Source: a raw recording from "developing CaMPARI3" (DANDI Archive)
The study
CaMPARI is a fluorescent calcium sensor that violet light converts permanently from green to red while calcium is high. Its fluorescence also dims reversibly on binding calcium, the opposite sign to GCaMP. To develop CaMPARI3, the authors expressed CaMPARI1 and candidate variants in mice with viral vectors and compared them by two-photon imaging of visual cortex.

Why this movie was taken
It is one of many recordings made to compare variants. Living mouse phpV7-6 (P60) expresses CaMPARI1 variant 7 after retro-orbital injection of a PHP.N-capsid virus; 950 nm, 120 µm deep by the recording's name. Visual stimulation was given, but type and timing are not stored. Left: fluorescence (active neurons should darken). Right: same area, dimming below each pixel's 85th percentile in the clip, in noise units, shown white (calcium rise lights up). 150 frames, 0.4 s apart (12 raw frames averaged), 0-59.6 s of a longer recording; 172x172 px crop of 512x512, enlarged 2-fold, smoothed in time and space. Crop and excerpt were placed using the authors' traces to include their clearest local dip, so not a random sample. Motion and bleaching uncorrected; faint flickering mottle is noise, and movement, bleaching, stray light or vessel shadows can also show. Scale unknown; view may be rotated or mirrored.

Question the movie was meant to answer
Does this variant's fluorescence change in cortical cells during visual stimulation, and if so where, when and for how long?

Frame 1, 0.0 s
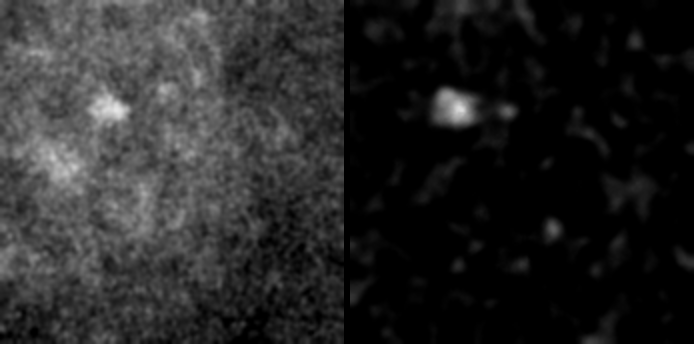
Neurons in the visual cortex of this adult mouse are making CaMPARI1 variant 7, delivered by a virus given into the blood. CaMPARI joins a fluorescent protein to calmodulin and a calmodulin-binding peptide. When a neuron fires, calcium enters through voltage-gated channels and binds the calmodulin, and the unconverted form dims until pumps and exchangers clear the calcium. The recording tests whether visual drive produces that reversible dimming; permanent conversion would need violet light, which is not described here.

At 120 µm, near the layer 1 to layer 2/3 border if the depth is right, the sensor fills a hazy meshwork, probably neuropil, with two brighter patches that are probably cell bodies. The darker tissue to one side could be weak expression or a vessel's shadow.

The compact bright cell already sits well below its own upper fluorescence level, since the dimming map lights up over it, while the other bright patch barely registers. The simplest reading is that this one neuron starts the clip with raised calcium. Because the map compares it with the whole clip, a later brightening from drift or focus change would look the same, so recovery in place is the test. A small neighbouring spot is weaker and could be a process or noise.

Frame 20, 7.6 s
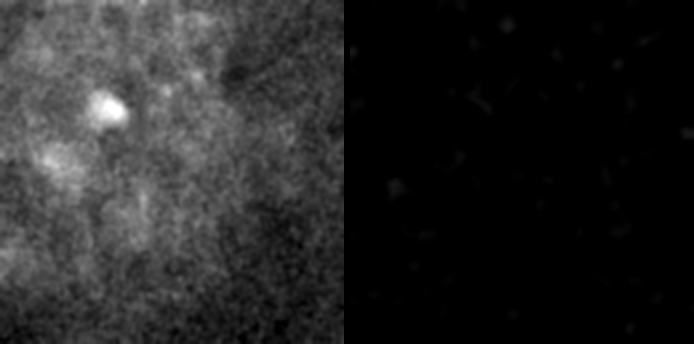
The compact neuron recovers: its calcium probably falls back toward rest, and the sensor unbinds and regains its fluorescence. For almost 3 s the soma's brightness over its surroundings stays about 30% below its later level, easing slightly near 1.2 s and deepening again by 2.4-2.8 s. About half of the dip remains at 4.0-4.4 s, and it is gone by 5.2 s, leaving the soma brighter in the same place through 7.6 s. Continued firing or repeated bursts until about 2.4 s could give this hold, followed by clearance through pumps and exchangers. The sensor may stretch both phases, because purified CaMPARI1 releases calcium at only 0.29 per second (PMC6202339) and this variant's rate is not given.

The other bright cell stays nearly steady, and bleaching would darken the neuron, so a change confined to this cell fits calcium best. The surrounding tissue also rises by a percent or two, far less than the soma, and no sideways shift accompanies the recovery. A local focus change is not excluded until the cell dims again. The small neighbouring spot is gone by 1.2 s while the soma remains dim, so it was probably noise. Without stimulus timing, this activity cannot be called visually evoked.

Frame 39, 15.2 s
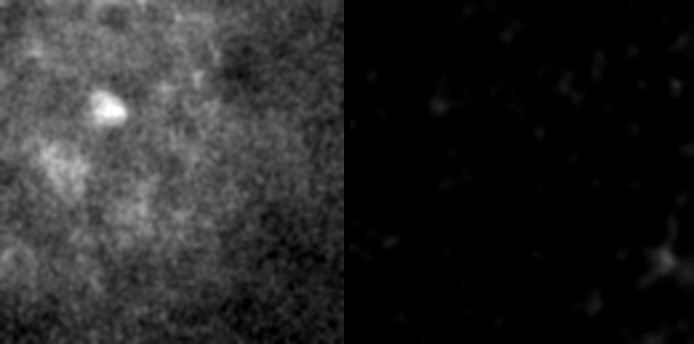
The compact neuron dims again, probably in a second calcium rise that is briefer than the first but reaches about three quarters of its depth. Its dimming is faint and patchy at 8.8 and 10.0 s, fills the soma at 11.2 s, when the cell has lost about a quarter of its brightness over nearby tissue, and is mostly gone by 12.8 s. A short burst of spikes would fit, with calcium entering over about two seconds and then being cleared. A smaller dip follows at 14.0-14.8 s, about half as deep and spread over the soma, so a few more spikes are possible although it is close to the limit of detection.

Repetition in the same unmoved soma, now with onset, peak and recovery all visible, favours activity over slow drift. Scattered tissue also dims at 11.2 s, but only by about 2% against 9% or more for the soma, and the other bright cell changes no more than the tissue. A brief field-wide drop therefore explains a small part at most; a very local focus change is harder to exclude.

By 15.2 s the neuron is near its upper level again. A small branched patch in the dark tissue now dims, too briefly sampled to call a process, vessel or noise.

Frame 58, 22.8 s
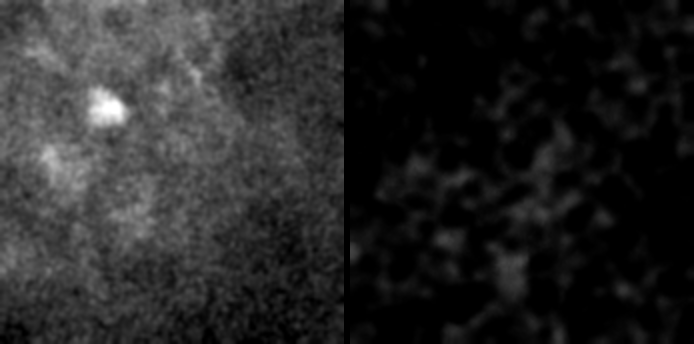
The compact neuron stays quiet: its soma remains bright and shows no dimming above the flicker through 22.8 s, so its calcium probably sits near rest after the two earlier dips.

The surrounding tissue behaves differently. Weak dimming starts in the darker tissue at about 17.6 s, spreads across most of the neuropil by 19.2-21.6 s, then clears from much of the dark side by 22.8 s while lingering centrally and reaching faintly over the second bright cell. Many axons and dendrites firing together could raise neuropil calcium this way. However, the change is slow, shallow and outlines no cell, so blood-vessel dilation absorbing more light, a slight focus shift or falling stray light fit at least as well. In other mice, the calcium-insensitive GFP also appears to dim in visual cortex when gratings are shown, through blood-vessel changes (PMC12119086). A uniform loss of excitation could cover the start, because the compact soma slips by about as much as the tissue until 18.8 s. It fits the later part poorly, since the soma is back at its upper level by 21.6-22.4 s while the central neuropil is still dim.

The branched patch is gone by 16.4 s and was probably noise or a brief passing disturbance.

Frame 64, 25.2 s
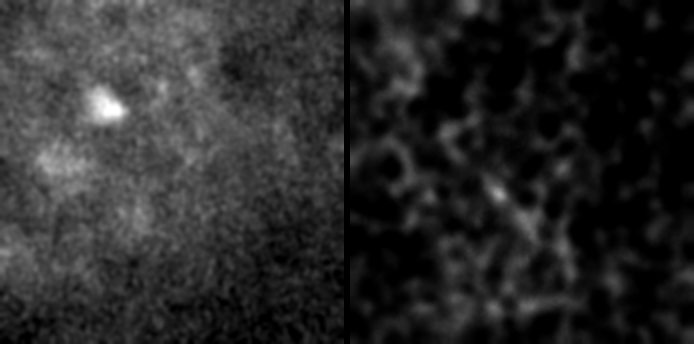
The diffuse neuropil dimming eases only in part by 24.0 s. The darker tissue and the upper neuropil nearly recover, whereas the central neuropil regains only about a quarter of what it lost and stays about 3% below its upper level. Whatever lowered the signal was therefore reversible in part of the tissue, which bleaching alone cannot explain, but shared calcium activity, a vascular effect and focus are not separated, and some lasting loss is possible centrally.

A different pattern then builds from 24.4 to 25.2 s, as the whole tissue begins to slip sideways. A short, oblique streak in the central neuropil dims most, with a weaker mesh around it. Its narrow shape would suit calcium entering a dendrite or axon, but no matching process stands out in the fluorescence, and a capillary or tissue displacement could produce it too. Displacement gains most weight, because the movement starts at the same moment and the second bright cell dims along a curved margin rather than throughout its soma.

The compact neuron shows no soma-wide dimming, so it probably remains near resting calcium. Whether the streak clears in place will help decide between a transient and lasting movement.

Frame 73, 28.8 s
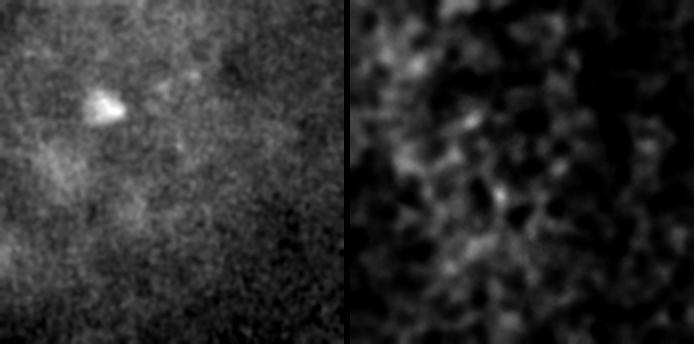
The central streak does not behave like one process filling with calcium and then clearing. Its lower half is gone by 26.4 s, while the spot at its upper end stays in place through 28.8 s. The spot's faint tail swings from oblique to nearly upright, then joins a changing mesh. A dendrite or axon would keep its course, so most of this pattern is probably slight tissue movement or noise. The lasting spot could still be a small process with raised calcium, or a capillary or shifted structure, since no matching neurite shows in the fluorescence.

A small shift in position or depth also explains the cells better. The compact neuron stays bright and dims only at a spot on its margin from about 27.2 s, so its soma calcium probably remains near rest. The second bright cell looks more diffuse by 28.8 s and dims along one side. Weak, patchy dimming then spreads again through the brighter neuropil, too vaguely to separate activity from focus or blood-flow effects.

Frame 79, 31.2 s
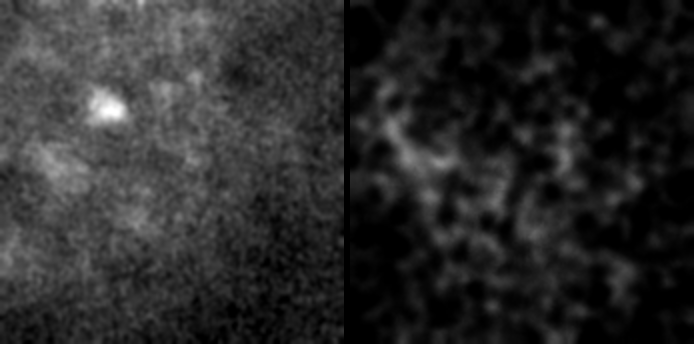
The tissue slips back to its earlier position, and the patchy neuropil dimming eases only partly. It holds until about 30.0 s, then weakens over the next second around the compact neuron, while the central neuropil remains several percent below its upper level. The sideways displacement that began near 25 s is largely undone by 31.2 s, so movement probably accounts for part of the relief. Shared calcium activity or blood flow could supply the rest.

The compact neuron probably remains near resting calcium. Its soma stays bright while dimming touches only its lower margin, strongest around 29.2-30.0 s and nearly gone by 30.8 s. The second bright cell dims along one flank as a crescent that sharpens at 30.0-30.4 s and thins by 31.2 s. Calcium in its cytoplasm should dim more than one edge, so the tissue's shift, perhaps with some tilt, fits better.

The central spot lengthens into an upright streak and keeps its place from 29.6 s until it fades at about 30.8 s. That makes pure noise less likely than I suggested, but a neurite, a capillary and a displaced edge all remain possible.

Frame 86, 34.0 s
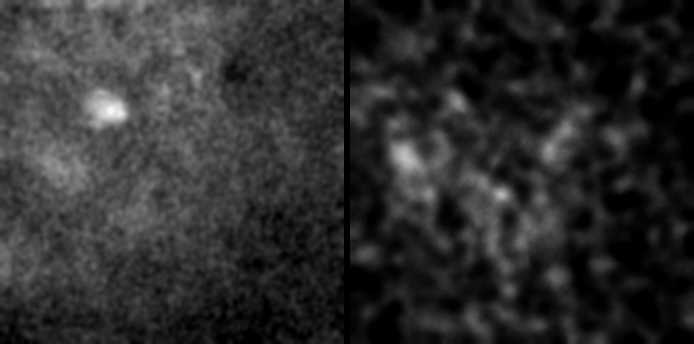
Both bright cells dim, and a small change in tissue depth or shallow calcium rises could each explain it. The compact neuron loses about 15% of its brightness over nearby tissue by 33.2-33.6 s. The loss is deepest at its upper margin but reaches the rest of the soma, and the tissue shows no sideways slip, so its calcium may be starting to rise rather than staying at rest.

The second bright cell's crescent breaks up at 31.6-32.0 s, with the strongest dimming shifting to its inner side. A compact patch then forms over the cell's upper part, peaks around 33.2-33.6 s and stretches along it by 34.0 s, while the cell looks fainter and more diffuse. A faint ring beside it could be cytoplasm around a sensor-poor nucleus, but no matching soma stands out.

Neighbouring structures change too. Two small puncta beside the compact neuron sharpen at 32.0-32.8 s and then blur, while a dark round gap, perhaps a capillary, becomes more distinct from 33.2 s. That suggests a slightly different plane, and keeps the neuron's shallow dip uncertain. A neuropil spot persists from 32.8 s, and the oblique streak returns near its old place, favouring a real structure there over noise.

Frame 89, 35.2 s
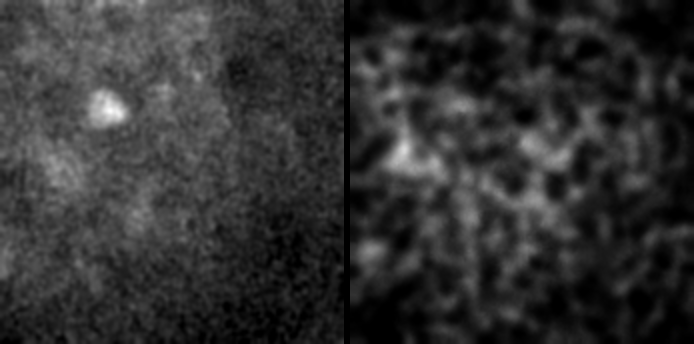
The compact neuron holds its shallow dip, so a small sustained calcium rise remains possible alongside a change in depth. Its soma stays roughly 15% below its upper brightness over nearby tissue from 34.0 to 35.2 s, while the dimming spreads from a marginal spot into a faint smudge over the soma. The smudge is no stronger than the surrounding mesh, so a calcium rise there is unproven. The cell also turns from oblong to rounder, and the dark gap that had become distinct blurs into the surrounding dark tissue. Both would suit another small change in plane, since the tissue does not slip sideways.

The second bright cell stays dimmed along its upper part, but the dimming changes shape: the ring beside it is most complete at 34.4 s, opens by 34.8 s and becomes a hooked band reaching past the cell by 35.2 s. Cytoplasm around a nucleus should keep its outline, so my suggestion of a perinuclear ring looks weaker. Some raised calcium in this cell remains possible because its dimming persists.

In the neuropil, the spot extends into a short oblique band by 34.4-34.8 s, then merges into a curving network by 35.2 s. A neurite carrying calcium would probably keep its course, so this too favours displacement or noise.

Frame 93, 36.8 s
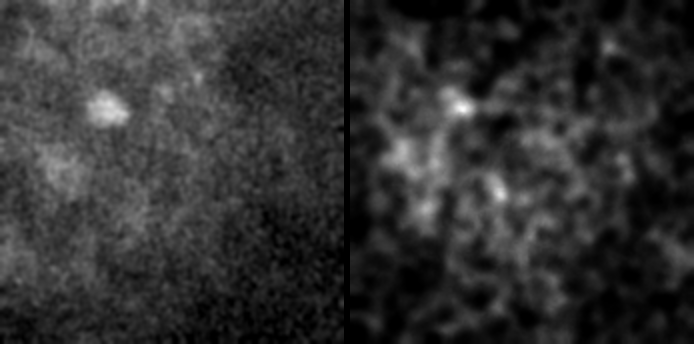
The compact neuron's dip deepens into a third clear dimming, probably as calcium rises with renewed firing. The shallow dip already present at 35.2 s grows from 15% to about 21% of the soma's contrast by 36.4 s. It becomes the strongest signal nearby by 36.0-36.4 s and holds through 36.8 s. It now sits over the centre and upper part of the soma rather than only its edge, and the soma itself looks less bright. Build-up over about a second fits a train of spikes better than one brief flicker. A change of depth still competes, because the dimming is uneven, the soma changes outline and a nearby punctum sharpens; recovery in place would help.

The second bright cell's dimming fills in to a broad patch by 36.0 s, making raised calcium there somewhat more plausible than I suggested. It then breaks into an upper patch, a strand alongside and a spot below, so displacement remains likely.

A central neuropil spot sharpens from 36.0 s and persists, but without a matching neurite its source is unclear.

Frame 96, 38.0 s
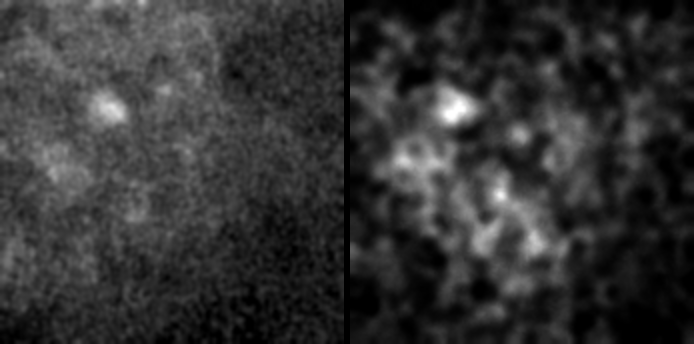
The compact neuron's third dimming deepens, so its calcium probably climbs further as firing continues. The signal slackens slightly at 37.2 s, then spreads from the upper spot across most of the soma by 37.6 s and becomes the strongest in the field at 38.0 s, when about 30% of the soma's contrast is lost. A stepwise rise over about two seconds would suit repeated bursts adding calcium faster than pumps clear it, although slow sensor binding could also smooth it.

A depth change is not excluded but has less support than before. The soma loses brightness mostly on one side, leaving a smaller bright core, yet the tissue does not slip sideways and its fine texture shows no clear change of plane. Recovery remains the test.

The second bright cell's dimming rearranges into two linked spots and a loop, a poor match to calcium filling a soma. The central neuropil spot stays put while two patches below it strengthen and join it by 38.0 s. The neuropil as a whole is also dimming, so shared calcium, blood flow or focus could all contribute, and no matching neurites appear.

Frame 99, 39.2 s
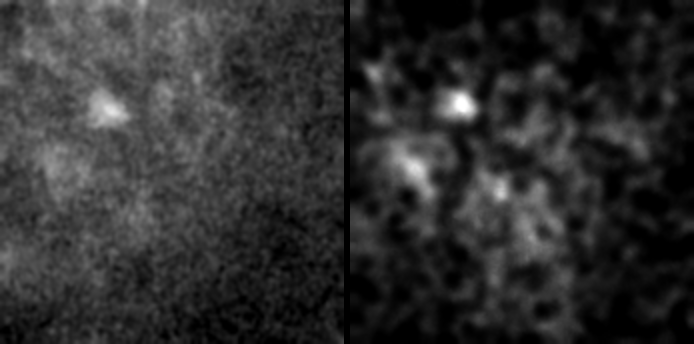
The compact neuron's third calcium rise probably peaks at about 38.4 s, when dimming fills most of the soma and has taken more than a third of its brightness over nearby tissue, about as deep as the dip that opened the clip. The signal stays strong at 38.8 s, then shrinks toward one upper side by 39.2 s as the soma brightens, so calcium is probably beginning to fall as firing eases and pumps and exchangers catch up. The rise was long: the soma had been shallowly dimmed since about 33 s, strengthened from 35.6 s and lost most in the last second before the peak. The start of recovery in place favours activity. The soma also becomes more triangular and nearby puncta change, so a small shift in depth could shape part of the signal, but no sideways slip accompanies it.

The second bright cell's linked spots and loop condense into an oblique band by 39.2 s, still a poor match to calcium throughout a soma. In the neuropil, the two patches below the central spot dissolve into a weak mesh, and the spot itself fades in place. Their partly shared decline with the neuron could reflect common activity, blood flow or a change in focus.

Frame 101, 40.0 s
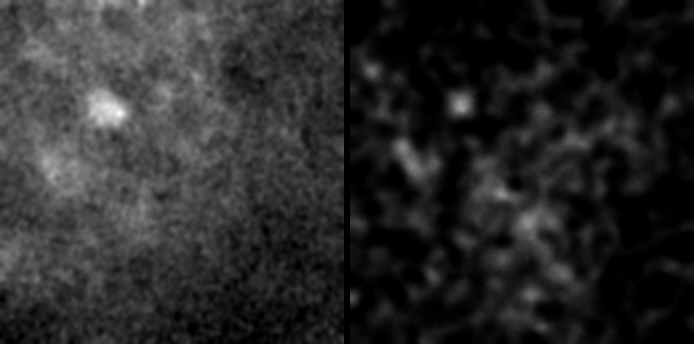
The compact neuron clears more than half of its third calcium rise by 40.0 s, probably because firing has stopped or slowed and pumps and exchangers now outpace entry. Its dimming weakens at 39.6 s and again by 40.0 s, shrinking to a small, faint spot over the upper soma while the cell brightens without moving. About 40% of the 38.4 s peak is left after 1.6 s, which is roughly the level of the shallow dip that preceded the peak. Purified CaMPARI1, which releases calcium at 0.29 per second (PMC6202339), would still keep about 63% of its signal after that time. This variant in warm tissue may therefore unbind faster, or part of the dip was not calcium. Repeated recovery in place strengthens the case for activity.

The decline is not private to this neuron. The second bright cell's band thins and bends into a hook as that cell becomes brighter and better defined, and much of the neuropil mesh fades too. A shared fall in activity, blood flow or tissue settling back in depth could link them. One neuropil patch below the central spot persists, so recovery is uneven, but its source remains unclear.

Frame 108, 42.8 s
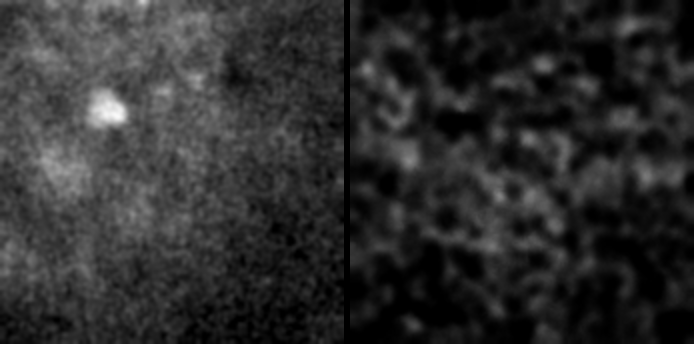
The compact neuron finishes recovering, its calcium probably back near rest. The last spot over its soma fades by 40.8 s and is gone by 41.6 s, and the cell keeps its place through 42.8 s. Two puncta beside it sharpen from about 40.8 s, suggesting another small change in plane, yet the soma does not dim with them. Not every such shift mimics a calcium rise here, which modestly favours activity for the third event.

The second bright cell loses its hooked band by 41.6 s, and only a small patch returns over its upper part by 42.8 s, too local to call a whole-cell calcium rise.

The neuropil dimming is weakest around 41.6 s, then spreads faintly across most of the field by 42.8 s, including the darker tissue. The fluorescence falls by about 2%, and the compact soma loses a similar small share. That uniformity suits an optical cause such as blood absorbing more light, focus or a small loss of excitation at least as well as shared calcium in axons and dendrites. A central neuropil spot persists but changes shape, so it is still not identifiable as a neurite.

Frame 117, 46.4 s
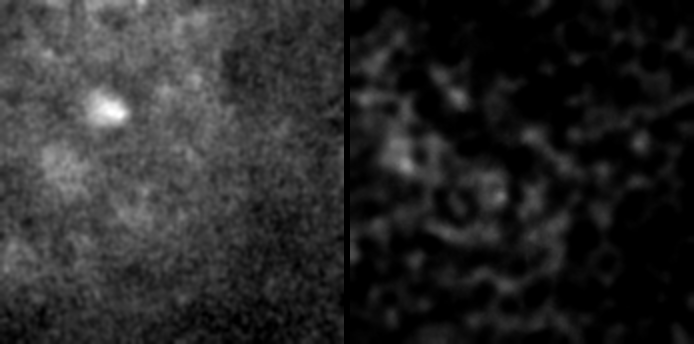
The compact neuron probably stays near resting calcium, and most of this interval looks like small tissue movement. A spot of dimming appears at its upper margin by 44.0 s, strengthens to 45.6 s and weakens by 46.4 s, but the rest of the soma never dims. The cell flattens from rounded to wedge-shaped over the same seconds, as expected if its upper edge slips out of the plane. A weak calcium rise confined to one side is possible but less likely. The third event, which filled most of the soma, remains better evidence of firing.

The second bright cell dims more clearly over its upper part, strongest around 44.8-45.2 s, then opens into a ring by 45.6 s and fades as the cell brightens. Some calcium entry could contribute, but the changing outline again favours displacement.

The diffuse dimming mostly clears from the darker tissue by 44.0 s, while compact neuropil patches grow through 44.8-45.2 s and then weaken. Their timing roughly follows the second cell's, so shared activity or shared movement could link them.

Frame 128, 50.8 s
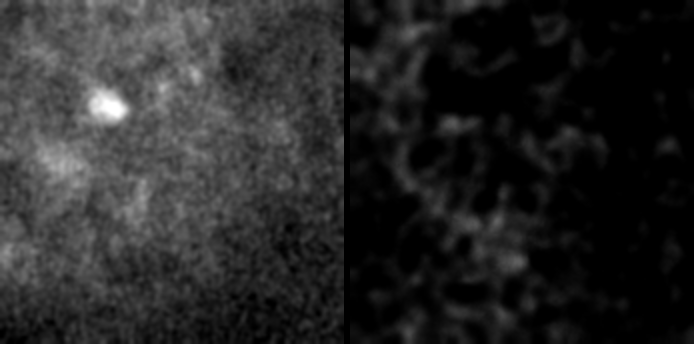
The second bright cell shows another dimming lasting about two seconds, which could include some calcium entry but more likely comes from tissue movement. The dimming gathers from a ragged strip into a compact patch by 48.0 s, stays strong at 48.8 s, weakens at 49.2 s and is lost by 50.0 s as the cell brightens. It covers only the upper, outer part of a cell that looks more diffuse meanwhile, and a thin arc along its margin is all that follows.

The compact neuron probably stays near resting calcium. Its soma remains bright while faint dimming sits at its upper edge until about 49.2 s, then appears at the opposite, lower edge by 50.8 s. Edges that alternate this way fit a small sideways or depth shift, and the nearby puncta sharpen at the same time.

A central neuropil spot holds its place to 49.2 s, briefly extending into a band toward the second cell. It dissolves as that cell recovers, so shared activity and shared movement remain inseparable.

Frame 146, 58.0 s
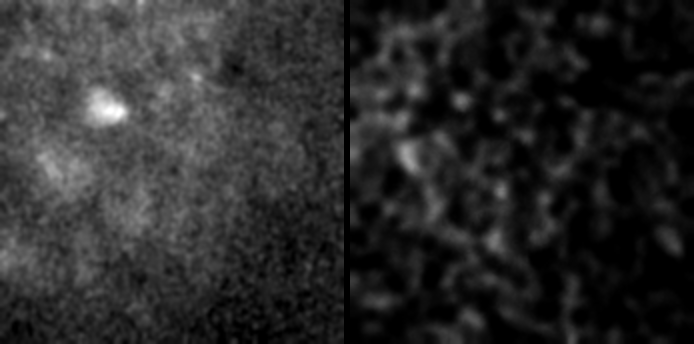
The tissue slips sideways and returns, and the second bright cell dims along one outer flank from 53.2 s. Some calcium entry is possible, but movement still fits better. The dimming appears as an upright strip, becomes a compact knot, eases around 55 s, then continues as an oblique band and a hooked wedge that strengthens by 58.0 s. It stays on the same side while the rest of the cell remains bright, whereas a calcium rise in the soma should involve more of its cytoplasm.

The compact neuron probably stays near resting calcium. Its dimming sits at the lower edge at 52.0 s, while the tissue is displaced. As the tissue returns, a faint ring forms around the soma at 53.2 s, part of a shallow dip that clears by about 55 s. A spot lies near the upper edge at 58.0 s as the cell turns wedge-shaped. The shallow dip reaches only about a third of the depth of the third event and follows the displacement, so a small calcium rise is possible but unproven.

Weak diffuse dimming spreads through the neuropil at 54.4 s, largely clears by 55.6 s and returns at 58.0 s. Each swing is about 2% and the compact soma shares it, so an optical or vascular cause fits as well as shared activity. A central spot recurs in the same place, favouring a real structure, but its identity remains unresolved.

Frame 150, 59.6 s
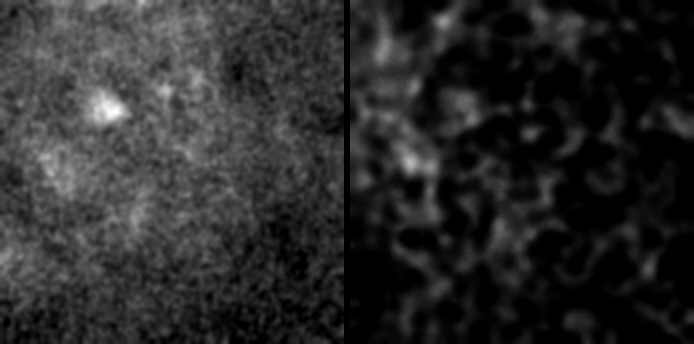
The compact neuron may be starting another calcium rise as the clip ends. Dimming confined to a spot near its upper edge at 58.0 s weakens, then returns more broadly by 59.2 s and covers much of the soma at 59.6 s while the cell looks fainter. It reaches less than half the depth of the third event. The last frame also looks noisier, perhaps because smoothing over time has no later frames to use, and nearby puncta sharpen, so depth change competes and recovery cannot be tested.

The second bright cell's flank dimming spreads inward from 58.8 s and joins a strand below. Calcium entry is possible, but the strand follows the cell's narrowing outline, again favouring displacement.

Across the minute, this variant probably reports reversible calcium rises in one neuron: one already under way at 0 s and gone by 5.2 s, a briefer one peaking at 11.2 s at about three quarters of that depth, and a longer one that begins shallowly near 33 s, peaks at 38.4 s and is over by 41.6 s. Neuropil activity remains unproven, and without stimulus timing none of these rises can be called visually evoked.

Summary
Firing neurons admit calcium through voltage-gated channels. CaMPARI's calmodulin binds that calcium and the unconverted protein dims until pumps and exchangers clear it. One compact neuron probably went through this cycle three times. It was already dimmed at 0 s, by about a third of its brightness over nearby tissue, held for almost 3 s and recovered by 5.2 s. It dimmed again from about 8.8 s, peaked at 11.2 s at about three quarters of that depth and was mostly clear by 12.8 s, with a small after-dip near 14.4 s. A third dip began shallowly near 33 s, strengthened from about 35.6 s, peaked near 38.4 s at about the depth of the first, and ended by 41.6 s. It may have begun another at 59.6 s.

A second bright cell dimmed repeatedly from about 24.4 s, but mostly along edges or one flank. Sideways tissue slips at about 25-31 s and 50-53 s explain some of this; depth changes may explain more. The neuropil, the mesh of axons and dendrites, sank slowly from about 17 s to 38 s, by up to 10% centrally, and had largely recovered by 56 s, with ripples of a few percent on top. Shared activity, blood flow and focus could all explain this. In other mice, calcium-insensitive GFP also dims in visual cortex when gratings are shown (PMC12119086).

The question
The movie answers partly. Fluorescence changes reversibly in one neuron, by about 9-15% of its brightness at the dips. In other mice CaMPARI1 dims by a median of about 10% in visual cortex neurons shown gratings (PMC9871923). The clearest evidence is the pair of early dips. The first is deep and soma-wide but its onset is missed; the second, at 11.2 s, shows onset, peak and recovery while the tissue and second cell change by only about 2%. The 33-41.6 s event is as deep as the first and has no sideways slip, but the second cell and neuropil dim and recover with it. The one at 59.6 s has no recovery to test it. At half depth the dips last about two to four seconds. Changes in the second cell and neuropil cannot be assigned to calcium. Without stimulus timing, no event can be called visually evoked, and a clip chosen for its clearest dip cannot show how often cells respond.

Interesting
First, the neuron's third dip builds in steps over about five seconds, then loses 60% of its depth in 1.6 s. That is faster than purified CaMPARI1 releases calcium (0.29 per second, PMC6202339), so this variant in warm tissue may unbind faster, or part of the dip was not calcium. My confidence is low to moderate. Simultaneous cell-attached recording would separate firing from sensor kinetics.

Second, the neuron and neuropil separate in both directions: at 11.2 s the neuron dims with little neuropil change, whereas at 21.6-24.4 s it is at its upper level while the central neuropil is dim. Local input and this cell's output may be only loosely coupled, or vessel dilation may be absorbing light. My confidence in the separation is moderate, and in its cause low. A calcium-insensitive second fluorophore with labelled vessels would distinguish these.

Third, a central neuropil spot drops sharply at about 25 s, as the tissue slips, deepens near 38 s and stays partly dimmed to the end, sometimes as a streak. So lasting a change suits a displaced structure or capillary better than a brief dendritic transient. My confidence is moderate that a structure exists and low about its identity. A z-stack with sparse neuronal and vessel labels, plus motion correction, would test it.

